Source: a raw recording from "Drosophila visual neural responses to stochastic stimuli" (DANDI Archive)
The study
The authors alter ion channel expression in single cell types of the fruit fly motion-detection circuit and ask how the timing of excitatory and inhibitory inputs relates to the speed tuning of the direction-selective T4 and T5 cells. Mi1 is one of the excitatory medulla inputs to T4.

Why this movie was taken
It is one of many recordings collected to measure the response dynamics of cell types with and without such manipulations. This living female fly carries RNAi against the calcium channel cacophony in Mi1; other flies in the set have other manipulations or none. One panel shows GCaMP6f fluorescence in Mi1 neurons in the optic lobe (brighter when calcium rises; 930 nm excitation). The 59.69 s clip is an excerpt from late in the session (raw frames 10137-10916 of 11576), 4 raw frames averaged per movie frame, about 0.31 s apart, assuming 13 Hz (the series header says 3 Hz, taken to be an error). Averaging hides fast signals. Visual stimuli were used, but their content and timing here are not stored. Frames appear already motion-corrected, so black margins or jumps may occur; lightly smoothed, fixed contrast, no bleaching correction. Stripes or uniform flicker are probably stray stimulus light. Scale not recorded; orientation may be rotated or mirrored. The excerpt was not chosen for its content and may be uneventful.

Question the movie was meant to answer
How does calcium in Mi1 neurons with cacophony RNAi vary over time during visual stimulation?

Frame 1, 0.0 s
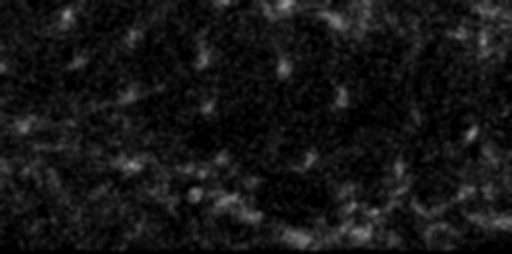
Mi1 neurons are columnar cells, one for each point the eye samples. Each sends a neurite through the medulla, with arbors in layers M1, M5 and M9-M10. In other work, Mi1 depolarises when light increases and L1 releases less glutamate. Glutamate-gated GluClα chloride channels and GABA receptors across several synapses produce this sign change; GluClα in Mi1 itself can be lost without abolishing ON responses (PMC6845231). Mi1 then releases acetylcholine onto T4 dendrites in M10, and the timing of this excitation relative to T4's other inputs helps set speed tuning. Cacophony is the pore-forming subunit of the Cav2 channel that admits calcium at presynaptic active zones. Its knockdown should weaken that entry and could change the size or time course of Mi1 calcium signals, although residual protein, other channels and internal stores may still supply calcium.

GCaMP6f here picks out separate compact spots across a dark central zone, probably Mi1 neurites or small arbors from neighbouring columns cut by the imaging plane; the darkness between them would be unlabelled cells. More continuous patches along two opposite margins are probably layered arbors, but I cannot assign layers without known orientation. Spots differ in brightness, which could reflect calcium, reporter level or neurite volume in focus. One frame therefore gives a dim baseline pattern, and cannot say whether any cell is responding.

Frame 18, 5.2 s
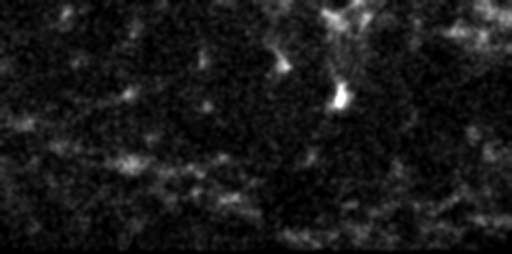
Calcium rises in a few Mi1 columns while most stay near baseline, so the signal is local. The strongest spot dips at about 1.8 s, then climbs for over three seconds and is brightest at 5.2 s. Its neighbour climbs from about 3.4 s and levels off after 4.3 s. Faint strands link the strongest spot to a nearby marginal arbor that brightens too, suggesting that calcium rises in connected parts of the same column, the spot perhaps being its M5 arbor. A second arbor farther along the same margin rises about as early, from about 2 s, so the activity is not confined to one column.

Local brightening in the eye's view probably depolarises these cells, though without stimulus timing spontaneous activity remains possible. GCaMP6f is faster than this ramp, so the slowness probably reflects sustained or repeated input. Cacophony knockdown has not abolished calcium signals; residual Cav2, other channels or stores could supply them, but without matched control recordings their size cannot be judged.

Arbors along the opposite margin dim, from falling calcium or a small focus shift; a focus shift alone poorly explains the selective rise.

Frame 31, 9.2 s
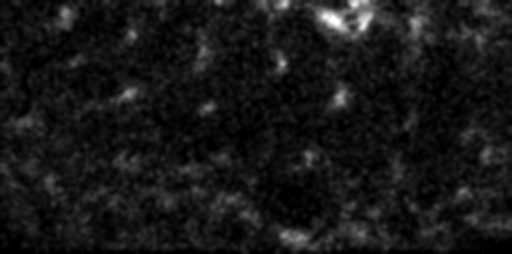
Calcium falls abruptly in the strongest Mi1 spot after a sustained plateau. It stays bright through 8.6 s, then drops by 9.2 s, quickly enough to fit calcium pumps and exchangers clearing the cytosol once drive weakens. Darkening in that column's view would do this: in other work, activating L1 hyperpolarises Mi1 and lowers its calcium (PMC6079023).

Neighbouring columns follow their own time courses. The adjacent spot fades between 6.5 and 8.0 s, whereas the next one along rises by 5.8 s and dims with the strongest spot at 9.2 s. This order is not a simple sweep; it probably reflects different local inputs, though spontaneous activity remains possible. Several other spots hold steady, arguing against focus loss alone.

The nearby marginal arbor brightens by 6.5 s and stays bright after its presumed partner falls. That weakens my suggestion that they report one column's activity together: the arbor may include other Mi1 cells, or retain calcium separately. The second arbor farther along the margin ends sooner, peaking at 6.8 s and fading by 7.4 s.

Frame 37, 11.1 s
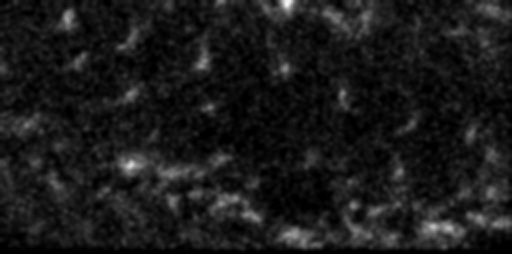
Calcium now falls in the marginal Mi1 arbor that had stayed high. It is still bright at 9.5 s, drops sharply by 9.8 s and is near baseline by 10.5 s, while the closest central spot fades more gradually to 10.8 s. Weaker depolarisation, then calcium extrusion and unbinding from GCaMP6f, would produce this second-scale decline. The arbor's late fall makes a shared column more plausible again, with calcium cleared more slowly or drive lasting longer there, although separate cells still fit.

Arbors along the opposite margin brighten instead, patchily from about 10.5 s and most strongly at 11.1 s, as does a small arbor next to the one that fell. Opposite changes fit different columns receiving different local light, or spontaneous activity. However, several central neurites also look longer and sharper, so a slight focus shift may contribute. The newest rise rests largely on one frame, and cannot yet be called a response.

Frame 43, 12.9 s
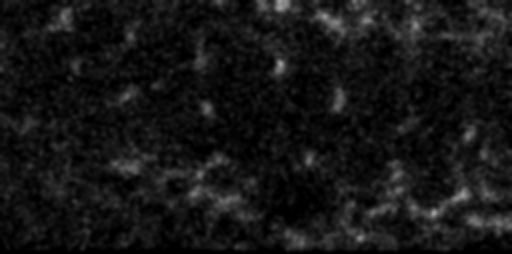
The opposite-margin Mi1 arbors do not simply fade after 11.1 s: some patches dim while others take over, and at least part of this was probably tissue movement rather than calcium. The patch brightest at 11.1 s loses about half its gain by 11.4 s, flickers and is back near baseline by 12.3 s. Two neighbouring patches hold until 11.4 s and fade by 12.0 s. As one patch fades, a thin curved process appears just beside it from 11.7 s and persists to 12.9 s, so the signal along that part of the margin stays raised overall. Calcium falling in one arbor while rising in its neighbour could produce this, but the replacement of one shape by another fits the plane shifting to a different depth of the neuropil. Several central neurites also end up slightly displaced in the same direction, as slanted processes would if the brain moved a little.

The central Mi1 spots change unevenly: one gains signal from 12.3 s, while others fade. Local activity may therefore continue, but no rise here compares with the earlier sustained one, and none can be tied to a stimulus.

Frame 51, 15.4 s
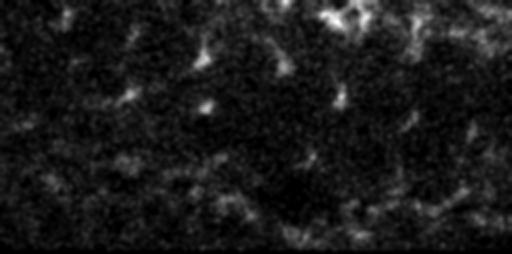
Calcium rises again in a group of neighbouring Mi1 columns, and the columns do not keep step. The marginal arbor, apparently the one that fell at 9.8 s, gains a little by 13.2 s, is very bright by 13.8 s and stays high through 15.4 s. A separate strand-like process farther along the margin rises as early, from about 12.9 s, and also stays high to 15.4 s, while the curved central neurite aligned with it barely changes. The central spot closest to the arbor on one side brightens at 13.8-14.2 s, then declines by 15.1 s. The next spot along rises only from 14.5 s, as the first fades.

The repeated rise shows that these cells can still admit calcium despite cacophony knockdown. A local light increase would explain it; the staggered timing could reflect a pattern moving across the eye, but the two arbors hold their signal while the central spots rise and fall in turn, which a brief sweep alone would not produce, and spontaneous activity remains possible. The fading spot also shows a strand toward the margin, so a slight focus shift may contribute, though it poorly explains the sustained arbor signals.

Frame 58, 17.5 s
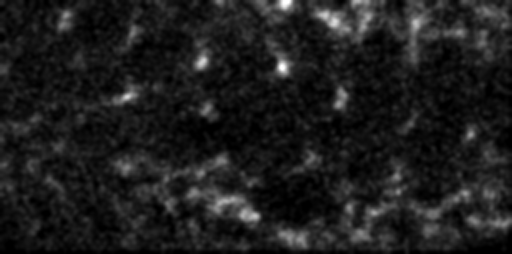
Calcium climbs again in the central Mi1 neurite that had faded by 15.1 s, and this time stays high. It is brightest at 15.7 s, then eases slowly and is still bright at 17.5 s. The neighbour that rose after it stays bright to 16.0 s, then falls by 16.6 s with only slight recovery, and a smaller spot beyond that peaks at 15.7 s and declines gradually. The columns therefore share a brief high near 15.7 s but clear calcium at different rates, probably because their excitatory drive ends at different times.

The marginal arbor, apart from a dip at 15.7 s, stays high until it falls at 17.2-17.5 s, while the central neurite remains bright. At 9.2-9.8 s the arbor outlasted its presumed partner, so this pairing gives little support for a shared column. The strand-like process farther along the margin peaks near 16.6 s and is still high at 17.5 s, without a matching rise in the curved neurite aligned with it.

Patches along the opposite margin gain modestly and unevenly, with shifting outlines, so small movements may contribute. Spontaneous activity remains possible.

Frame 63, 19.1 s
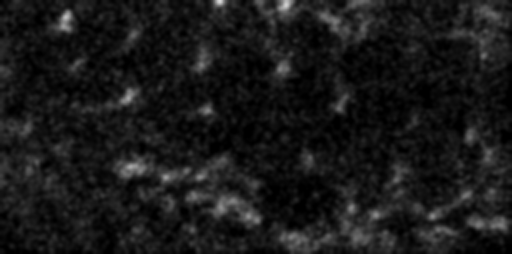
Calcium returns toward baseline in several Mi1 columns, at different rates. The central neurite that had stayed high declines stepwise over about 1.5 s, from bright at 17.5 s to modest at 19.1 s. Its neighbour on one side holds until about 18.5 s before fading, while the one on the other side is already weaker by 17.8 s and recovers only briefly at 18.5 s. A nearby marginal arbor keeps appreciable signal through 17.8 s, then loses much of it by 18.2 s.

The arbor's quick fall fits calcium extrusion after drive stops. The central neurite's slide looks slower than GCaMP6f decay alone would need, so its depolarisation probably wanes gradually, or Mi1 clears calcium slowly there; without control flies, neither can be tied to cacophony loss. Neurites farther away stay visible and one gains slightly, so decline is not general. Small changes in neurite outline suggest movement contributes, including to the late, patchy gain along the opposite margin.

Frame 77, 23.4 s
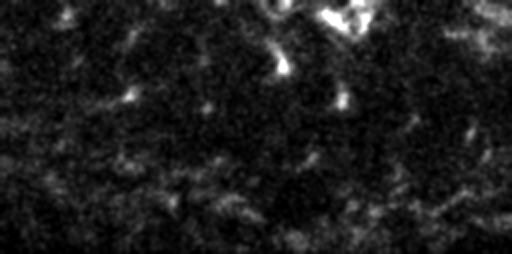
Calcium surges again in the same small group of Mi1 columns after about two seconds near baseline. The central neurite and the marginal arbor near it stay dim through 21.8 s, start up at 22.2 s, are both very bright by 22.8 s and keep climbing to 23.4 s, a faster onset than the three-second climb before 5.2 s. The next neurite along gains only modestly by 22.8 s and is clearly bright at 23.4 s. Abrupt depolarisation, probably from a local light increase, would explain the onset; the lag may reflect later or weaker drive, though spontaneous activity remains possible.

By 23.4 s calcium also lights a strand from the central neurite toward a marginal patch beside the brightest arbor, rather than toward that arbor itself. This further weakens my early pairing of the two as one column: the arbor may belong to the later-rising neighbour or to other Mi1 cells.

Most distant neurites change little, so the surge is local. Arbors along the opposite margin fade gradually, from falling calcium or slight movement.

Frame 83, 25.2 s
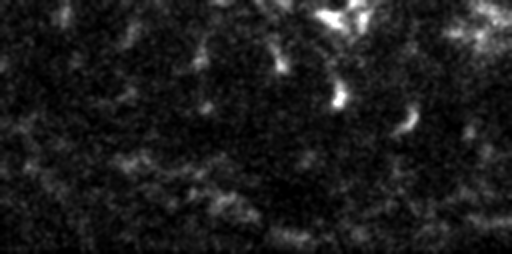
Calcium spreads stepwise along a row of Mi1 columns, as if drive were passing from one to the next. The central neurite that surged first stays bright to 24.3 s, then weakens, clearly so by 25.2 s. Its neighbour strengthens from 24.3 s and is very bright from 24.6 s, while the next neurite along, barely visible at 23.7 s, climbs from 24.3 s and is bright by 24.9-25.2 s, together with a marginal arbor beyond it. A light edge or patch crossing the eye would probably depolarise the columns in this order. At 13.8-15.4 s, however, the first column was followed by its neighbour on the opposite side, so no direction is fixed, and unrelated local inputs or spontaneous activity remain possible: the column beyond does not follow, and the one on the other side gains weakly and unsteadily.

The brightest marginal arbor stays high throughout, whereas the patch linked to the central neurite dims by 24.0 s, before that neurite does. Calcium may clear faster in the patch, or it may contain other Mi1 cells. Slight movement alone poorly explains the ordered rises.

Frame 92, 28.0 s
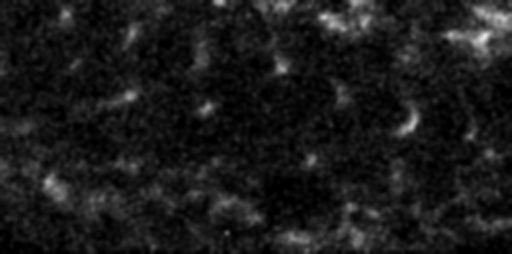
Calcium falls in several neighbouring Mi1 columns almost together, while the column at the end of the row keeps its signal. The neurite that surged first recovers from its dip and is bright from 25.8 to 27.1 s, so its earlier weakening was not the end of its response. Its neighbour stays very bright to 26.2 s, eases by 27.1 s, then drops steeply by 27.7 s as the first falls too. The modest gain in the neurite on the other side also ends by then, and the brightest marginal arbor declines more gradually.

This shared fall weakens my idea of drive passing along the row, since the first column should have fallen first. Darkening across several columns would probably hyperpolarise them and let pumps clear calcium, though spontaneous activity remains possible.

The end column dips briefly at 25.8 s, recovers and persists. The separate marginal arbor beyond it, which rose with it, stays on a high plateau, and the strand-like process aligned with the end neurite slowly gains. Continued local drive probably sustains them, and general focus loss explains the pattern poorly.

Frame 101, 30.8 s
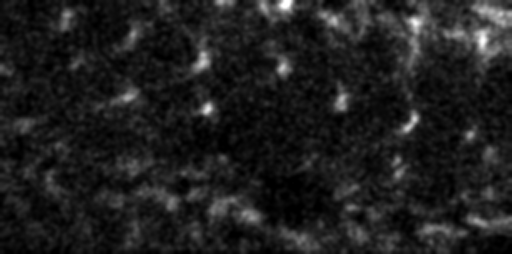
Calcium ebbs slowly in the end Mi1 column while it surges in the marginal process above it, and a neurite on the far side of the row also rises. The end neurite is bright at 28.3-28.6 s, weaker by 29.8-30.2 s and only partly recovered at 30.8 s. The marginal arbor that was brightest in the last surge keeps fading to about 30.2 s, whereas the arbor beyond the end column stays on its plateau. Waning depolarisation with continuing calcium extrusion would explain the declines, while drive persists or begins elsewhere.

The process leading from the margin toward the end neurite about doubles in brightness, mostly after 28.9 s, and nearly joins the neurite by 30.8 s. They are probably parts of one Mi1 cell, but the process gains while the neurite stays below its peak, so either calcium rises locally in one compartment, a different cell is active, or more of the process enters the plane. The far-side neurite climbs from 28.3 s, is brightest at 29.5 s, drops by 29.8 s and brightens again at 30.8 s. Local light or spontaneous activity could drive it.

Several scattered neurites dim at 30.2 s and brighten together at 30.8 s, while patches along the opposite margin come and go. Slight brain movement probably contributes, so I would not call this last change a shared visual response.

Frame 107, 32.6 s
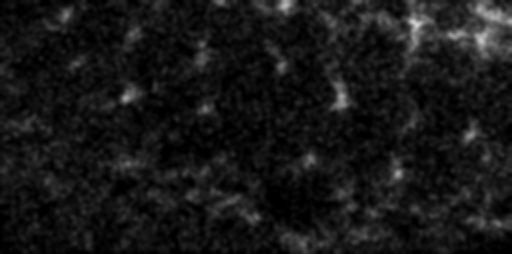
Calcium probably falls in several Mi1 columns while one rises briefly, on top of a fluctuation shared by much of the field. The end column's curved neurite weakens by 31.1 s, partly recovers at 32.0 s and is barely visible at 32.6 s. Two or three neurites farther along also lose signal from about 31.4 s. This fits drive tapering off while pumps clear calcium.

The neurite beside the end column differs: it dims at 31.1-31.4 s, climbs from 31.7 s, peaks at 32.3 s and stays visible as others fade. A local input could have depolarised this cell, though the rise is modest and spontaneous activity remains possible.

Many neurites and opposite-margin patches brighten together at 32.0 s and dim by 32.6 s, so slight movement or stray light probably contributes. The marginal process near the end neurite stays bright after that neurite fades, and the link between them is lost. That weakens my suggestion that they belong to one cell, although the connection may simply have left the plane.

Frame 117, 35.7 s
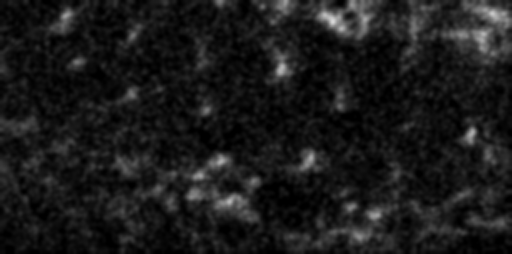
Calcium surges in the marginal Mi1 arbor, apparently the one that led earlier surges. It is dim through 35.1 s, up by 35.4 s and bright at 35.7 s, when the nearest central neurite, apparently the one that surged first at 22.8 s, also brightens. This recurring pairing suggests shared local drive, probably a light increase, without requiring one cell. The onset spans two frames and is weaker so far than the earlier surge, and spontaneous activity remains possible.

Just before this, calcium ebbs in the next neurite along, which peaked at 32.3 s. It holds until 33.5 s, is weaker by 34.2 s and is faint by 35.1 s. That slide is slower than GCaMP6f decay alone should need, so its drive probably tapers off. It has barely recovered by 35.7 s, so this column has not joined the surge. The process above the end column ebbs slowly too, but the arbor beyond it remains high, now for more than ten seconds.

Another neurite, toward the opposite margin, gains from 33.5 s and stays bright, whereas arbor patches on that margin sharpen mainly at 35.7 s. Slight movement could contribute there, but poorly explains an arbor appearing so strongly while its neighbours change little.

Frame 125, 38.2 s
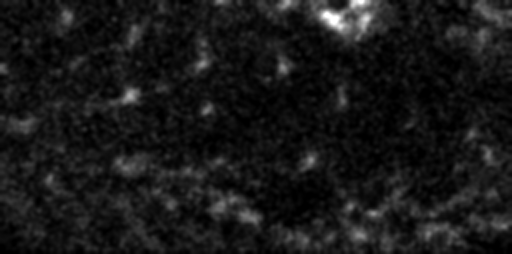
Calcium stays high in the surging marginal Mi1 arbor, so its onset by 35.7 s was a real, sustained rise, while the long elevation in the arbor beyond the end column finally ends. The surging arbor eases slightly around 36.9 s, then strengthens to its brightest at 37.8-38.2 s. The far arbor, high since about 24.3 s, falls from 36 s and has lost about half its brightness by 38.2 s, and the process above the end neurite fades to baseline by 36.9 s. Drive to that end of the row has probably ceased. Opposite changes along one margin argue against a simple focus shift.

The central neurite nearest the surging arbor peaks at 36.0 s and is weaker by 37.2 s, though still visible. They start together but diverge, so they probably belong to different cells or receive drive of different duration. A neurite on one side gains unsteadily from 36.9 s, and one farther along brightens only at 37.8-38.2 s. Local light reaching these columns later could explain this, but the gains are modest and spontaneous activity remains possible.

The arbor patches on the opposite margin keep their signal to 36.9 s, so their appearance at 35.7 s was not just one-frame movement. They then fade, although a differently placed patch at 37.8 s suggests slight movement too.

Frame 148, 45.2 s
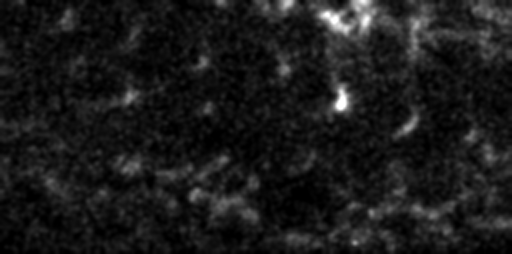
Calcium clears from the marginal Mi1 arbor, then surges again with a different partner. The arbor weakens by 39.4 s and is near baseline by 41.8 s, as extrusion after drive ends would produce; it partly recovers by 44.0 s and is bright at 45.2 s. The neurite beside the end column, modest until 42.8 s, leads it slightly: it is clearly stronger at 44.0 s and very bright at 45.2 s, with a faint strand toward the arbor. The neurite that led earlier surges does not join. The recurring pairing I described at 35.7 s is therefore not fixed: the arbor may belong partly to this neighbour, though it rose without it then.

The marginal process aligned with the end column climbs from about 42.8 s, while the column's curved neurite stays faint until about 44.6 s and is bright only at 45.2 s. Their overlap keeps my one-cell suggestion possible, but the process leading by over a second means that calcium would have to rise in one compartment first. A local light increase over both columns would explain these surges, though spontaneous activity remains possible. Opposite-margin patches strengthen around 40.6-41.8 s, then fade unevenly, with slight movement probably contributing.

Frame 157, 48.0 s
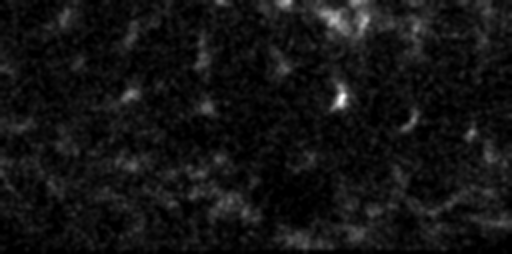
Calcium ebbs slowly in the Mi1 neurite that surged last and in the marginal arbor near it, and the two fall in parallel. Both stay very bright to 46.2 s, ease by 47.1 s and are clearly weaker at 48.0 s, though the neurite remains the brightest in the field. Rising and falling together, with a faint strand between them, makes a shared column more plausible for this surge, but the arbor's earlier independent rises suggest it also contains other Mi1 cells. The decline is slower than GCaMP6f decay alone should need, so drive probably tapers off rather than stopping.

The end column's curved neurite dims at 46.8-47.1 s and partly recovers, while its aligned marginal process weakens overall; this neither confirms nor excludes one cell.

Farther along, a small neurite gains from 46.8 s, peaks at 47.4 s and fades by 48.0 s. Brief local depolarisation could explain it, whether visual or spontaneous, but several nearby neurites change outline then, so slight movement may contribute.

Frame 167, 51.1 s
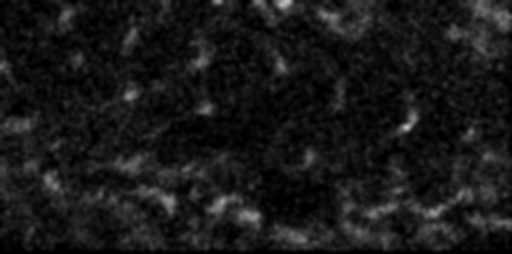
Calcium clears from the Mi1 neurite that surged last, and rises in the end column beside it. The first neurite fades quickly from 48.0 to 48.9 s, is close to baseline by 49.5 s and is faint by 51.1 s, as calcium extrusion after drive ends would produce. The nearby marginal arbor instead holds its signal to 48.6 s, then flickers downward and still shows some signal at 50.8 s. This divergence weakens the shared-column reading I drew from their parallel fall.

The end column's curved neurite is weak at 48.6-49.2 s, gains unevenly from 49.5 s and is brightest at 50.8-51.1 s. A local light increase could explain it, though spontaneous activity remains possible. Its aligned marginal process does not rise with it; a marginal arbor farther along gains modestly from 50.2 s instead, so the one-cell suggestion loses support again.

Opposite-margin arbors sharpen together into thin, curved outlines at 51.1 s, so slight movement probably contributes alongside any calcium rise.

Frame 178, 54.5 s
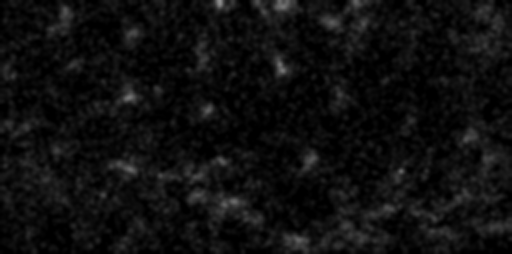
Calcium rises in turn in several widely spaced Mi1 columns, each for only about one to two seconds, on top of a change shared by the whole field. The curved neurite that was brightest at 51.1 s weakens by 51.7 s and is faint by 52.3 s, while the next neurite toward the tissue edge strengthens, then eases by 53.2 s. Farther across the central zone, one neurite peaks at 52.0-52.3 s; its neighbour surges later, at 53.2-53.8 s, with a faint strand running from it, and another climbs to 53.8 s. Brief local light increases could depolarise each column, but the order follows no simple sweep, and spontaneous activity remains possible.

The whole field dims at 51.7 s, steps up by about a fifth at 52.3 s, stays up to 53.8 s, then falls by about a third at 54.5 s. These steps also reach the dark gaps between neurites, and the last comes with a small displacement, so movement or changing background light probably contributes. The final fall therefore cannot be read purely as calcium clearance. The later surges exceed the shared change and are more likely real. A compact opposite-margin patch brightens sharply at 52.3 s but largely fades by 52.9 s, too briefly to separate calcium from movement.

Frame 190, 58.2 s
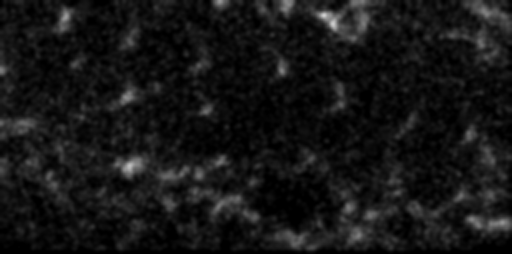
Calcium stays modest in most Mi1 columns, with a few unsynchronised local changes and no sustained surge. One central neurite, faint at 54.5 s, strengthens by 55.7 s, holds to 57.5 s and then weakens slightly, largely a return from the shared dimming. A small process nearer the opposite margin rises more clearly, peaks at 55.7-56.3 s and ebbs by 58.2 s, while the neurite nearest the opposite margin fades over about two seconds. Separate local inputs may drive these columns, with slow tapering as drive wanes, though spontaneous activity remains possible.

A marginal arbor begins to brighten around a darker centre at 57.8 s and gains more by 58.2 s, when a compact arbor opposite also gains. The first rise spans two frames, so it is probably not a flicker; the second rests on one. Fresh depolarisation could explain them, but several outlines sharpen at once, so a focus shift may contribute.

Many neurites and opposite-margin arbors recover by 55.7 s, dim at 56.3 s and partly recover at 56.9 s. The shared dimming at 54.5 s was therefore mostly transient, supporting movement or background light over general calcium clearance. Cacophony knockdown still leaves measurable calcium changes, but their size cannot be judged without matched control recordings.

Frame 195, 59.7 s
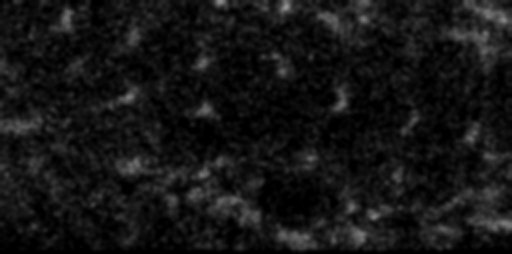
Calcium probably makes a brief excursion in the marginal Mi1 arbor, then clears. Its signal climbs to a peak at 58.5 s, strongest along one limb, drops by 58.8 s and is near baseline from 59.1 s. With a rise that began before 58.2 s, the excursion lasts little more than a second; the subsecond fall fits extrusion and unbinding from GCaMP6f after short-lived drive, in contrast to the arbor's earlier surges lasting seconds. Local light or spontaneous activity could have supplied that drive, although a slight focus shift could still contribute.

The compact arbor opposite loses much of its gain by 58.5 s and recovers only partly, so its rise is less convincing as a calcium event. One neurite near the tissue edge is much brighter at 59.1 s, but in a single frame, so it may be noise or movement. Most central neurites only fluctuate, their outlines shifting slightly.

The clip therefore ends with most columns at modest calcium. Cacophony knockdown leaves both sustained and apparently brief Mi1 signals, but without stimulus timing or matched control recordings, their altered size or speed cannot be established.

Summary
Mi1 neurons are columnar cells, one per point the eye samples. In other work, a light increase depolarises Mi1 as L1 releases less glutamate, through inhibition distributed over several synapses (PMC6845231), and Mi1 then excites T4. Here calcium rose in a few columns at a time, while many others stayed near baseline.

One column climbed slowly to 5.2 s and fell at 9.2 s. Neighbouring columns and marginal arbors rose again, out of step, at about 13-17.5 s. The clearest surge began at 22.2 s, recruited columns along a row by 25.2 s, and ended in several of them almost together at 27.7 s; the end column kept its signal at 28.0 s. An arbor beyond it stayed high for about twelve seconds, from 24.3 to 36.9 s. The brightest arbor surged again from 35.4 s to about 39 s, and with a different neurite at 45.2 s. Later changes were mostly smaller or briefer, and by 59.7 s most columns were at modest levels.

Local light probably drove the surges, though spontaneous activity remains possible. Slight movement or background light probably caused the field-wide fluctuations, such as the rise at 52.3 s and the fall at 54.5 s.

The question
The movie answers this partly. Calcium in Mi1 neurons carrying cacophony RNAi varies column by column: irregular surges lasting from about one to twelve seconds rise from a dim baseline, and neighbours often differ in onset and decay. The frames at 0.0 and 59.7 s show the low state, 15.4 and 45.2 s show surges in different columns, and 28.0 s shows the end column active after its neighbours fell.

Calcium signals therefore persist under this knockdown, whose efficiency is unknown here. The movie cannot show whether they follow the stimulus, because its timing is missing, or whether the RNAi changed their size or speed. In a clip from one unmanipulated fly the longest rise lasted about 5 s, and in clips from two other knockdown flies about 6-7 s, so the longest surges here are not a consistent feature of the genotype; stimulus, plane and movement also differ. Averaging hides fast kinetics.

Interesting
1. The brightest marginal arbor changes partners. It rose with one central neurite at 22.2 and 35.4 s, but with its neighbour at 45.2 s. Its two limbs rose and fell together throughout (correlation 0.97), so it behaves as one unit rather than as separately active cells, and its calcium is probably partly independent of the neurites. I am moderately confident that the pairing changed, less so of the cause, because out-of-focus light may blend the limbs. Sparse labelling with volumetric imaging would test it.

2. Some signals are slow: the twelve-second arbor elevation, and declines such as 17.5-19.1 s and 46.2-48.0 s, which look slower than GCaMP6f decay alone should need. Drive may be sustained and taper, or calcium clearance may be slow. Confidence is low to moderate, since focus can drift. Brief flashes with simultaneous voltage and calcium imaging, in knockdown and control flies, would separate these.

3. Columns along a row rose in order at 22.2-25.2 s, but at 13.8-15.4 s the first of them was followed by its neighbour on the opposite side. Patterns crossing the eye in different directions could do this, but the near-simultaneous fall at 27.7 s argues against a simple sweep. Confidence is low. Receptive-field mapping, stimulus-locked repeats and recordings in darkness would test it.

